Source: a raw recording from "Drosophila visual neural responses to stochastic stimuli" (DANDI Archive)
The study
The authors image neurons of the motion-detection circuit in the optic lobe of living Drosophila viewing visual stimuli, and alter ion channel expression in single cell types to ask how input timing sets the speed tuning of motion detection. T4 cells (light edges) receive excitation from Mi1 and Tm3 and inhibition from Mi4 and CT1.

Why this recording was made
It is one of many in the collection, not chosen for what it shows, and may be uneventful. It is a control female with no manipulation listed (Mi1_ArcLD); other files have NaChBac, a bacterial sodium channel, in Mi1. The single panel shows two-photon fluorescence (930 nm excitation) of ArcLight, a voltage indicator in Mi1 that dims slightly on depolarisation. The excerpt lasts 59.69 s: 195 frames, each averaging 4 raw frames, about 0.31 s apart assuming 13 Hz (the series header says 3 Hz, taken to be an error). Averaging hides fast signals, and voltage changes may be too small to see. The stimulus during the clip and the scale are not recorded. Stored frames appear motion-corrected, so black margins or jumps can occur; stripes or uniform flicker are probably stray stimulus light. Smoothing 1 px, fixed contrast, no bleaching correction; orientation may be rotated or mirrored.

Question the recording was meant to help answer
How does Mi1 membrane voltage vary over time during visual stimulation in an unmanipulated fly, for comparison with flies with altered channel expression?

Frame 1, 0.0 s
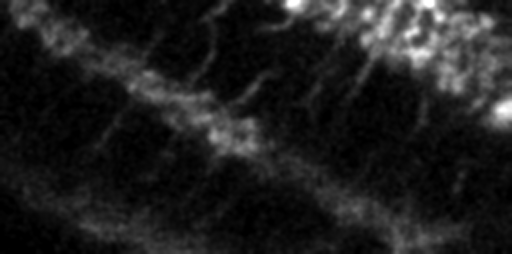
Mi1 neurons are columnar cells of the fly medulla, roughly one per column, that relay light increments from the lamina to T4. In other work, each has a soma in the outer rind, dendrites in layers M1 and M5, and an axon reaching M9-10 (PMC5991427), where its cholinergic terminals excite T4. Mi1 signals largely through graded voltage, depolarising to brightening, so its membrane and channel properties help set the timing of the input T4 compares with neighbouring columns. ArcLight in the membrane tests that timing directly: depolarisation should dim it slightly. This control fly supplies the unmanipulated baseline.

Here, the Mi1 population forms three roughly parallel layers of neuropil, joined by thin neurites seen only where they cross the optical plane: a thick, very bright one, a narrower middle band and a dim one. These are probably M9-10, M5 and M1 in that order. In other work the inner medulla holds Mi1's largest grouped arbor (PMC6079023). In another control fly of this dataset, thin fibres run along the outside of the matching dim layer, as neurites from rind somata should, and nothing labelled lies beyond the dense one. The small ring-like profiles in the dense layer are then terminal branches, not somata. Brightness differences mostly reflect labelled membrane and focus, so this single frame cannot reveal whether Mi1 is at rest or responding.

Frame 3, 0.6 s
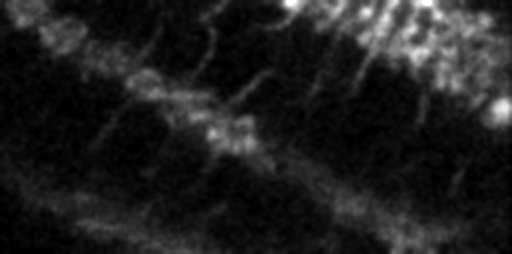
Mi1's columnar organisation shows more clearly, but there is no convincing sign of a voltage response. Along the middle band the arbors separate into compact, roundish clusters with dimmer centres, spaced at fairly regular intervals. Each is probably the local branching of one Mi1 in its column, so the band is a row of parallel visual channels sampling neighbouring points in space.

The thin neurites on both sides of this band look longer and sharper than at the start, having been fainter or shorter a third of a second earlier. Processes cannot grow and retract that fast, so the living brain probably moved slightly relative to the focal plane, changing how much of each neurite was captured. Such movement alters ArcLight brightness independently of voltage. The brightest layer gives off neurites toward the middle band, as a dense field of Mi1 terminals should, since each axon arrives there after passing through its M5 arbor.

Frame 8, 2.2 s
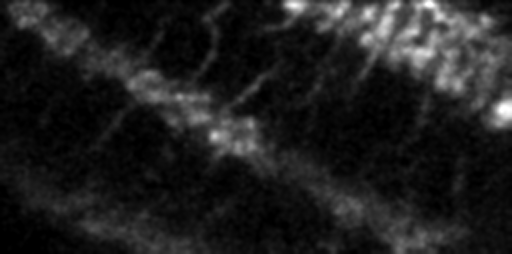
The Mi1 population shows no voltage response I can distinguish from movement over these 1.6 s. A depolarisation shared by the array should dim ArcLight along a whole layer, and a local light increment should dim adjacent columns together. Instead, the column-sized clusters keep roughly the same brightness, while individual neurites fade and return out of step with one another. One leaving the brightest layer is captured over a longer stretch at 0.9 s, a shorter one by 1.5 s, a longer one again at 1.8 s, and is faint now. This reversible change fits small brain movements through the focal plane. Graded responses could still be present but too small or too brief to survive averaging.

The dark-centred profiles in the brightest layer are smaller than one columnar cluster, whereas Mi1 somata should be about column-sized, and some streaks there run parallel to the neurites. Both fit a dense arbor layer, probably M9-10, in which several fine terminal branches belong to each cell.

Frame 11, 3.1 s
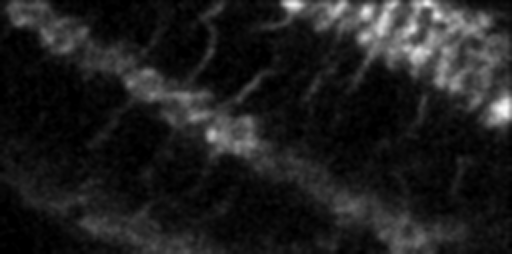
The Mi1 array again shows no voltage change that I can separate from movement. The column-sized clusters of the middle band and the dense outer arbor keep about the same ArcLight brightness, with no lasting dimming along a layer or across neighbouring columns. Mi1 could be steady, or its graded responses could be too small or too brief for these averaged frames.

The wiring is clearer than the signalling. Several neurites between the brightest layer and the middle band are now sharper, including one that was shorter at 2.5 s, probably because the focal plane cuts along them better. A short process also shows beside the dim third layer, running toward the middle band. Mi1 processes on both sides of the middle band support it being M5, with each cell carrying its signal from the dim layer, probably M1, to the dense one, probably M9-10. No single neurite can be followed through all three layers.

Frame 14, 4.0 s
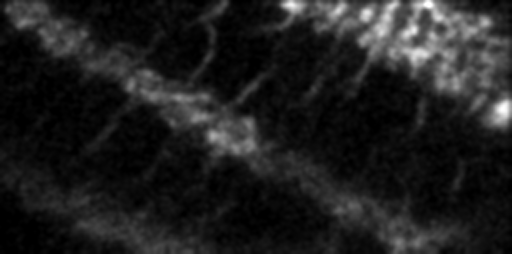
The Mi1 population still gives no voltage response that I can separate from movement. At 3.4 s the middle band and dense arbor look softer, then sharpen again by 3.7 to 4.0 s. A shared depolarisation should dim ArcLight in all compartments and leave their outlines intact. Here the opposite holds: fine membrane detail is briefly lost, while the average ArcLight signal of each layer stays within its usual fluctuation, and only the brightest cluster and some neurites are fainter. A brief shift of the brain relative to the focal plane explains this better, although a small response hidden beneath it cannot be excluded.

The Mi1 neurite running from the middle band toward the dim layer, faint at 3.4 s, is now captured over a longer stretch, with a fainter one roughly parallel beside it. These add support for columnar processes continuing beyond the probable M5 arbors.

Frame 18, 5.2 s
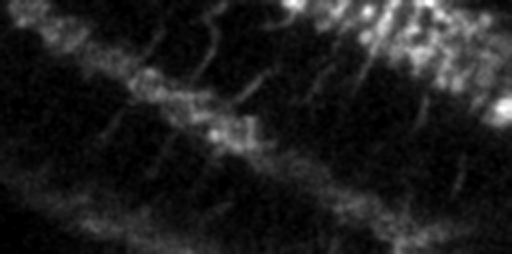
The Mi1 array still shows no voltage response that stands apart from movement. The dense arbor looks smoother at its far end, beside the very bright spot, but its ArcLight signal there stays level while the membrane pattern changes. A local depolarisation should dim the membrane without rearranging it, so a slight tilt or shift through the focal plane is more likely.

One Mi1 neurite is newly informative: it can now be followed as a straight streak from the gap well into the dense layer, among other streaks parallel to it. Axial processes running into the layer further favour arbors over packed somata. Where the layer's far edge can be seen, near the bright spot, the labelling stops without passing a neurite onward. That is what M9-10 should look like, because these arbors end the cell, whereas M1 must send a neurite on to the soma. Most of the far edge lies outside the view, so this is weak support.

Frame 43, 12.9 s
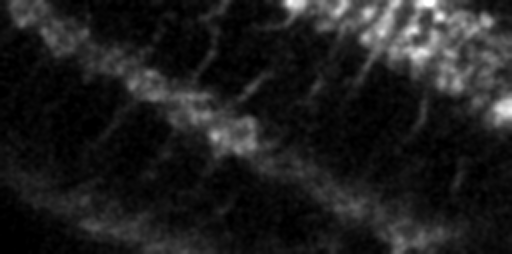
The Mi1 population holds its ArcLight baseline to within a few percent over these 7.7 s, with no lasting dimming along a layer or in a run of neighbouring columns. This longer stretch argues against a large, sustained depolarisation, and against bleaching fast enough to imitate one. It says less about brief or small responses: in other work Mi1 calcium rises transiently at light onset and then settles to a smaller plateau (PMC13211874), and frame averaging could hide the transient. The far end of the dense arbor becomes more streaked at 9.2 s and then returns to its earlier pattern, which supports movement rather than local signalling there.

The neurite beneath that end appears as a short segment at 6.5 s, but at 9.2 s and again now it can be followed farther, curving toward the middle band. It is probably an axial Mi1 process that weaves through the focal plane, so many of the isolated segments in the gap may be parts of continuous processes linking the layers.

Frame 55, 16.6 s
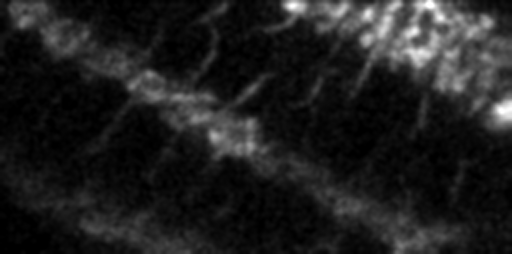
The Mi1 population dims slightly and together early in this interval: from 13.2 to 14.2 s ArcLight is about 2 to 3% lower on average across the three layers, most at the far end of the dense arbor and the opposite end of the middle band (about 5%). The membrane pattern does not change, and dimming is the sign of depolarisation, so a small shared response is possible. The dip is no deeper than the recording's ordinary wander, though, and cannot be called one. By 16.6 s the dense arbor alone is about 5% brighter, while the other layers stay level.

The best evidence concerns the columnar wiring. At 14.8 s, neurites meet both sides of the same ring-like cluster in the middle band, roughly in line with each other: one comes from the direction of the dense arbor, the other runs toward the dim layer. This is what a single Mi1 should look like as it passes through its M5 arbor, although the join is hidden within the cluster and neither end can be traced to an outer layer. The second neurite is shorter at 15.4 s and long again now, so movement still decides how much is captured.

Also at 15.4 s, a segment in the gap links up into one streak reaching the dense arbor, then looks broken again, which supports isolated segments being parts of continuous processes.

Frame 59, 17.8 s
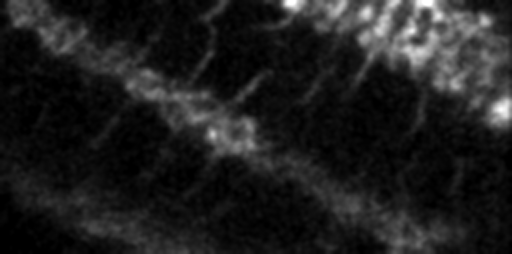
The Mi1 population again gives no voltage response that I can separate from movement: ArcLight does not dim steadily along any layer or across neighbouring columns over these 1.2 s. At the end the arbors and neurites move together by a small amount as the focal plane catches different processes, which fits slight brain movement.

That shift adds to the columnar picture. A faint neurite now leaves the brightest column-sized cluster of the middle band and heads toward the dim layer, roughly parallel to the one already followed from a neighbouring part of the band. More than one column therefore sends a process this way, as expected if each Mi1 continues through its M5 arbor to the next layer. In the opposite gap, a segment that looked bent and isolated now forms a straighter, longer streak pointing to the dense arbor, though its join there is still faint. Neither observation identifies M1 or M9-10.

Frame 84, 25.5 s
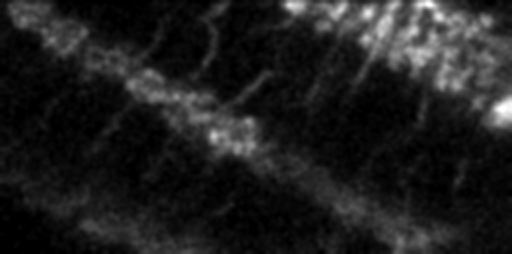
The Mi1 population still holds its ArcLight baseline to within about 3% over these 7.7 s, with no dimming that lasts along a layer or runs through neighbouring columns. Any sustained depolarisation must be smaller than that, while brief graded responses remain untested.

Small movements of the brain do reveal more of the cells' continuity. At 24.3 s, the neurite beneath the far end of the dense arbor can be followed in a faint curve well toward the middle band. At the same moment, a very faint streak runs from the brightest column-sized cluster almost to the dim layer; now only a short segment remains. If that streak is one process, it is the closest view yet of Mi1 continuing between its probable M5 arbor and the dim layer, probably M1. The middle band is also sharper now toward its end farthest from the dense arbor, resolving further ring-like clusters in a row, which supports one arbor per column.

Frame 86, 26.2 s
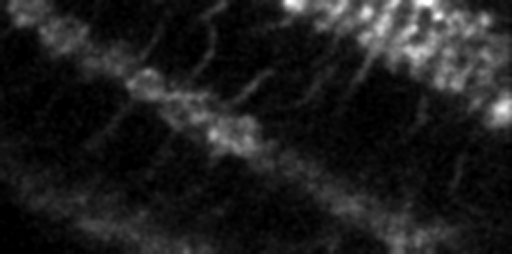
The Mi1 population shows no voltage response I can separate from movement over this 0.7 s. The one candidate lies at the far end of the dense arbor, where ArcLight drops in the last frame: by about 10% below its usual level in the very bright spot, 7% in the adjoining arbor and 5% in the next stretch, while the middle band and dim layer hardly change. A depolarisation would have that sign, and a local one could be strongest in part of one layer. However, the nearby neurite blurs and fades much more, the spot had been unusually bright at 25.5 s, and one averaged frame is too little to call a response. A small tilt through the focal plane would do the same.

The same shift captures other Mi1 processes better. A neurite descending from the dense arbor, straight at first, now bends near its lower end toward the middle band, supporting a winding path between layers. On the other side, the process below the clearest ring-like cluster can be followed somewhat farther toward the dim layer, as expected of an axial neurite continuing past its probable M5 arbor.

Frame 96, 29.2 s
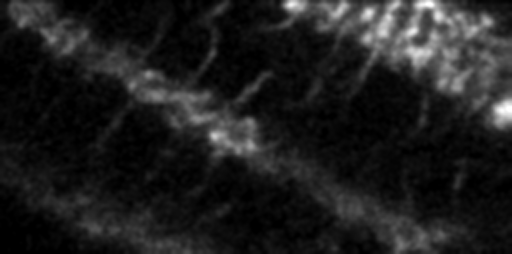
The Mi1 population still holds its ArcLight baseline over these 3 s, with no dimming that lasts along a layer or runs through neighbouring columns. The very bright spot stays about 5 to 10% below its usual level until 27.7 s and only then returns, whereas the arbor next to it is back to normal by 26.8 s. If a shared depolarisation had dimmed both, they should recover together, so the difference favours a change in how the focal plane cuts each of them, although brief responses remain possible.

The changing focal plane exposes more of the columnar wiring. The neurite beneath the far end of the dense arbor bends toward the middle band at 27.1 and 28.3 s, but only its straight upper part is caught now. At 28.3 s a thin process also tapers out of the arbor's edge beside the bright spot, probably another Mi1 axial neurite starting across the gap. Beyond the middle band's brightest cluster, short segments again lie toward the dim layer, but they do not line up well enough to assign to one cell.

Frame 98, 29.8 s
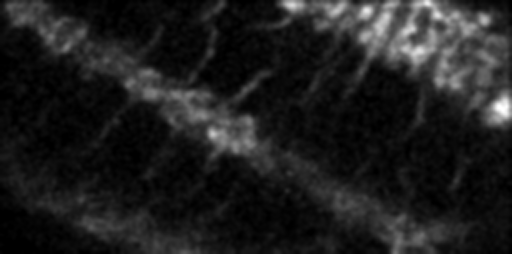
The Mi1 population shows no voltage response I can separate from movement over this 0.6 s. ArcLight is 2 to 3% dimmer in parts of the dense arbor, the sign expected for depolarisation, but the brightest middle-band cluster and the very bright spot are brighter by 4 and 7%, so the compartments do not change together. The membrane pattern changes too, all three layers shift slightly together, and a ring-like cluster farther along the middle band sharpens, so a small displacement of the brain is more likely.

The clearest gain is in how Mi1 neurites meet the middle band. At 29.5 s, one from the dense-arbor side can be followed into the band, at the edge of the brightest cluster, whereas before and after it fades near the border. This supports axial neurites entering their probable M5 arbors rather than ending in the gap. Now a process also joins that cluster's opposite side and points toward the dim layer, but the two cannot be traced through as one cell.

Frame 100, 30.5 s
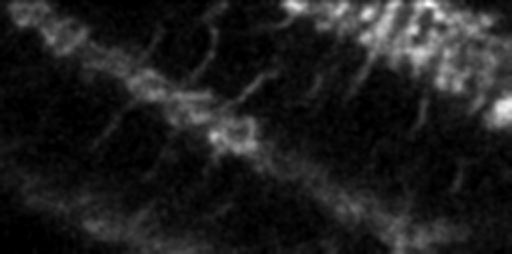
The Mi1 population again shows no voltage response that I can separate from movement. At 30.2 s the brightest middle-band cluster and the dense arbor are a few percent dimmer than a moment before or after, the sign expected for depolarisation. This lasts one averaged frame, lies within the usual frame-to-frame variation, and is not shared by the neurites or the dim layer, so it does not amount to a response.

The new plane shows how an Mi1 arbor is built. The brightest cluster in the middle band, uneven at 29.8 s, is now a nearly closed ring around a dark centre, and the cluster at the far end of its row stays ring-like too. The dark space is probably filled by unlabelled partners; if this band is M5, these could include L1 terminals, which in other work help define that layer (PMC5991427) and inhibit Mi1 (PMC6079023), so that Mi1 depolarises when light increases. An arbor wrapped around its column's core would suit collecting one point's input, but the partners cannot be seen here.

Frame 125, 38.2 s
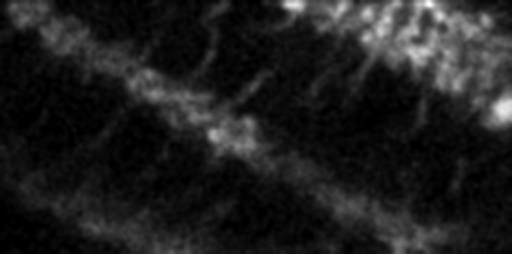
The Mi1 population holds its ArcLight baseline for another 7.7 s, with no dimming that lasts along a layer or runs through neighbouring columns. Arbors in all layers look softer now, but their average signal is unchanged and only one or two thin neurites are fainter. Loss of membrane detail without loss of ArcLight signal points to movement, not depolarisation. Brief graded responses remain untested.

The columnar wiring gains its clearest support at 32.9 s, when two parallel neurites leave neighbouring parts of the middle band toward the dim layer, roughly one cluster-width apart. That spacing is what one axial process per column should give, as each Mi1 carries its own point's signal through its probable M5 arbor. On the other side, a segment in the gap extends to the dense arbor at 31.7 and 36.9 s, again showing continuity between layers. The cluster's ring is less complete now, so its closed outline at 30.5 s depended partly on the plane.

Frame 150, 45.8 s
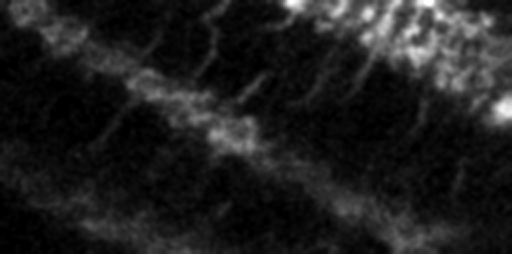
The Mi1 population now shows the largest shared ArcLight change so far, and it is a brightening. From 39.4 to 40.6 s the dense arbor, the middle band, the dim layer and most neurites gain about 4 to 7% together, drop back for one averaged frame at 40.0 s, and return to baseline over the next second or two. Outlines and fine detail stay much the same, as a voltage change should leave them. ArcLight brightens on hyperpolarisation, and in other work Mi1 hyperpolarises when light decreases (PMC6079023), so a population response to darkening is possible. A change in excitation or a small shift in depth could also lift every compartment at once, and without the stimulus record these cannot be told apart. There is no comparable shared dimming.

Several columns' axial processes are now seen side by side. Between the dense arbor and the middle band, neighbouring neurites run roughly parallel, and at least three curve the same way at their lower ends. A shared bend suggests the columns themselves curve through this gap, so neighbouring Mi1 cells stay in order and the map of visual space is probably kept between layers. On the other side, two parallel neurites leave the middle band again at 39.4 s, repeating the 32.9 s view, but only one is clear now.

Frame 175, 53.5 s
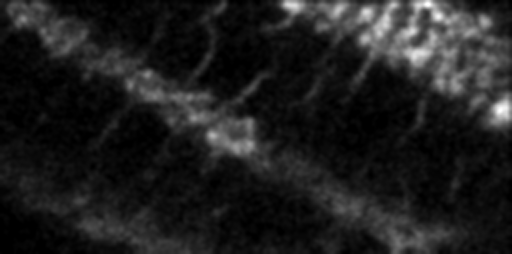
The Mi1 population holds its ArcLight baseline to within about 4% over these 7.7 s, with no dimming that lasts along a whole layer or runs through neighbouring columns. Local brightness in the dense arbor fluctuates without a matching change in the other layers, so movement remains the likelier cause, and brief graded responses are still untested.

The two ends of the axial path are clearer, though in different cells. The neurite that stopped short of the middle band at 45.8 s reaches it at 48.3 s and again now, beside the brightest cluster. Its neighbour, a segment in the gap, links up to the dense arbor at 49.8 s and again now. Together they support each Mi1 carrying voltage continuously between its probable M5 and M9-10 arbors. Toward the dim layer, a short segment lengthens at 51.1 s, parallel to the other processes there, then shortens again. It is probably another column's axial neurite on its way to or from M1.

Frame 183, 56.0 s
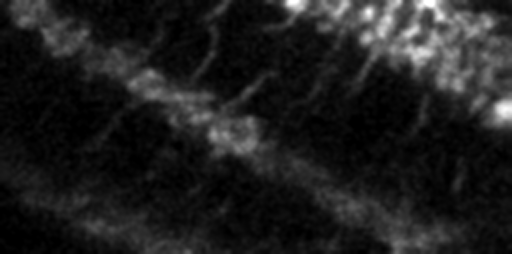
The Mi1 population as a whole holds its ArcLight baseline, but one group of columns now gives the best local candidate for depolarisation. From about 55.1 s to the end of this interval the brightest middle-band cluster is roughly 5% dimmer, its neighbour about 3 to 4%, and the neurite that joins the brightest cluster about 10%, while both ends of the middle band and most of the dense arbor stay level. Dimming confined to adjoining columns and their process, with the cluster's outline kept, is what a small light increment should produce. It is only about as large as the slow wander elsewhere, however, and these arbors also look slightly blurred, so a small shift in depth is at least as likely.

The axial wiring now extends to another column. At 53.8 s, a faint neurite on the dense-arbor side, farther along the middle band than those followed before, can be traced to the band's edge, while two roughly parallel processes leave the opposite side toward the dim layer. This adds support for each column having its own Mi1 path through the probable M5 layer, although no single cell can be traced across it. The brightest cluster is again more ring-like at 56.0 s, as at 30.5 s, which supports an arbor surrounding an unlabelled core.

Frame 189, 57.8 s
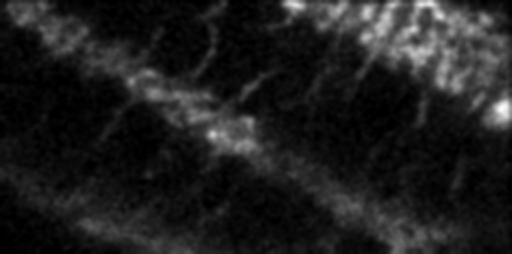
The Mi1 columns that had dimmed recover abruptly. The brightest middle-band cluster, still 7% low at 56.9 s, is 7% above its usual ArcLight level at 57.2 s, immediately after one of the largest image displacements of the recording. A graded depolarisation could end that fast, but recovery tied to a jump in position favours a change of focal plane as the cause of much of the dip. The cluster's closed ring at 56.6 s is also uneven now, with one edge brighter, and a voltage change should not redraw membrane outlines.

The same movement helps follow one axial process. The neurite beneath the far end of the dense arbor is a short, straight piece at 56.6 s, curves toward the middle band at 57.5 s, and now has a very faint continuation in that direction. This repeats the path seen at 24.3 s, so the curve probably belongs to the Mi1 process itself, though its entry into the band is not visible. On the other side, a neurite is again clearly joined to the middle band and points toward the dim layer, consistent with each cell linking its probable M5 and M1 arbors.

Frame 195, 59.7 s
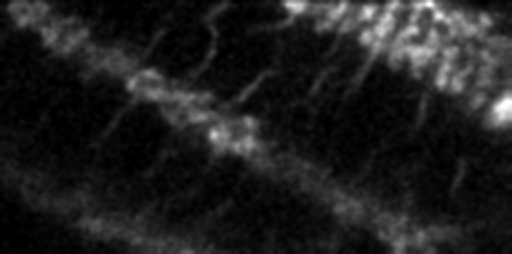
The Mi1 population ends the clip without dimming. Over these 1.9 s the dim layer and the two ends of the middle band are about 4 to 7% brighter in ArcLight than usual, while the dense arbor stays level. Brightening is the sign of hyperpolarisation, but a voltage change spreading through whole cells should reach the dense arbor too, so a tilt of the tissue is as likely. The very bright spot also looks fuller in the last frame, and it shifts with the neighbouring arbor.

Several columns' axial processes are now sharp together. Between the dense arbor and the middle band, neighbouring neurites run parallel, one meeting the arbor and another, farther along, reaching the band's edge. On the opposite side, the process leaving the clearest ring-like cluster extends farther toward the dim layer, with a fainter one beside it. This fits one Mi1 per column passing from M1 through a probable M5 arbor to M9-10.

As a control, this minute shows a population without a large, sustained depolarisation. Response timing would need faster samples aligned to the stimulus and averaged over repeats.

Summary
Mi1 neurons carry light-increment signals from the outer medulla to T4 as graded voltage, with roughly one cell per column. ArcLight in their membranes reveals three arbor layers joined by thin neurites: a dim one, a middle band and a dense one, probably M1, M5 and M9-10 in that order. The dense layer fits the inner medulla, where Mi1 has its largest grouped arbor in other work (PMC6079023), and another control fly shows fibres outside the dim layer but nothing labelled beyond the dense one.

From 0 to 59.7 s each layer's ArcLight, averaged over about 4 s, stayed within roughly 3% of its median (5% in the dim layer), with no sustained shared dimming. The largest shared change was a brightening of about 4 to 7% in all three layers at 39.4 to 40.6 s. A weaker shared dip (about 2.5%, 13.2 to 14.2 s) and a local one of about 5% in the brightest middle-band cluster (55 to 57 s) have the sign of depolarisation but do not exceed ordinary wander. Small movements exposed the wiring: neurites on both sides of one middle-band cluster (14.8 s), parallel processes from neighbouring columns (32.9 s), and neurites reaching the middle band (29.5, 48.3, 53.8 s). This fits each Mi1 passing its signal through M5 between the outer and inner medulla, though no single cell was traced throughout.

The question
The movie answers this only in small part. Mi1 in this control fly showed no large, sustained depolarisation, and bleaching was slight (the dense arbor fell about 2.5% over the minute, the other layers did not). A shared dip of 4% lasting 1.2 s would usually have stood out; one of 2 to 3% often would not. The movie does not show how voltage follows the stimulus, because its timing is unknown and frames average about 0.3 s; in other work Mi1 calcium shows a transient and then a sustained plateau at light onset (PMC13211874). The softening at 3.4 and 38.2 s was movement without a drop in mean signal. A steady appearance does not mean silent cells, and one fly supports no comparison with NaChBac. Raw-rate traces from single arbors, aligned to the stimulus and averaged over repeats, would be needed.

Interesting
1. All layers brightened together at 39.4 to 40.6 s, with outlines kept. Mi1 may have hyperpolarised to darkening; a change in excitation or in depth is the alternative. The brightening is clear, its cause is not. The stimulus record, or a second voltage-insensitive label, would decide.

2. The brightest middle-band cluster, its neighbour and a joining neurite dimmed together at about 55 to 57 s. This could be a local depolarisation, but recovery came with a jump in position, so a focal shift is at least as likely. Repeats aligned to the stimulus would test it.

3. Middle-band arbors form rings around dark cores (30.5, 56.0 s). Each Mi1 may wrap unlabelled partners, such as L1 terminals, in its column. The rings are convincing, although their closure varies with focal plane; the partners are a guess. Two-colour imaging with labelled L1, or connectome reconstruction, would test this.

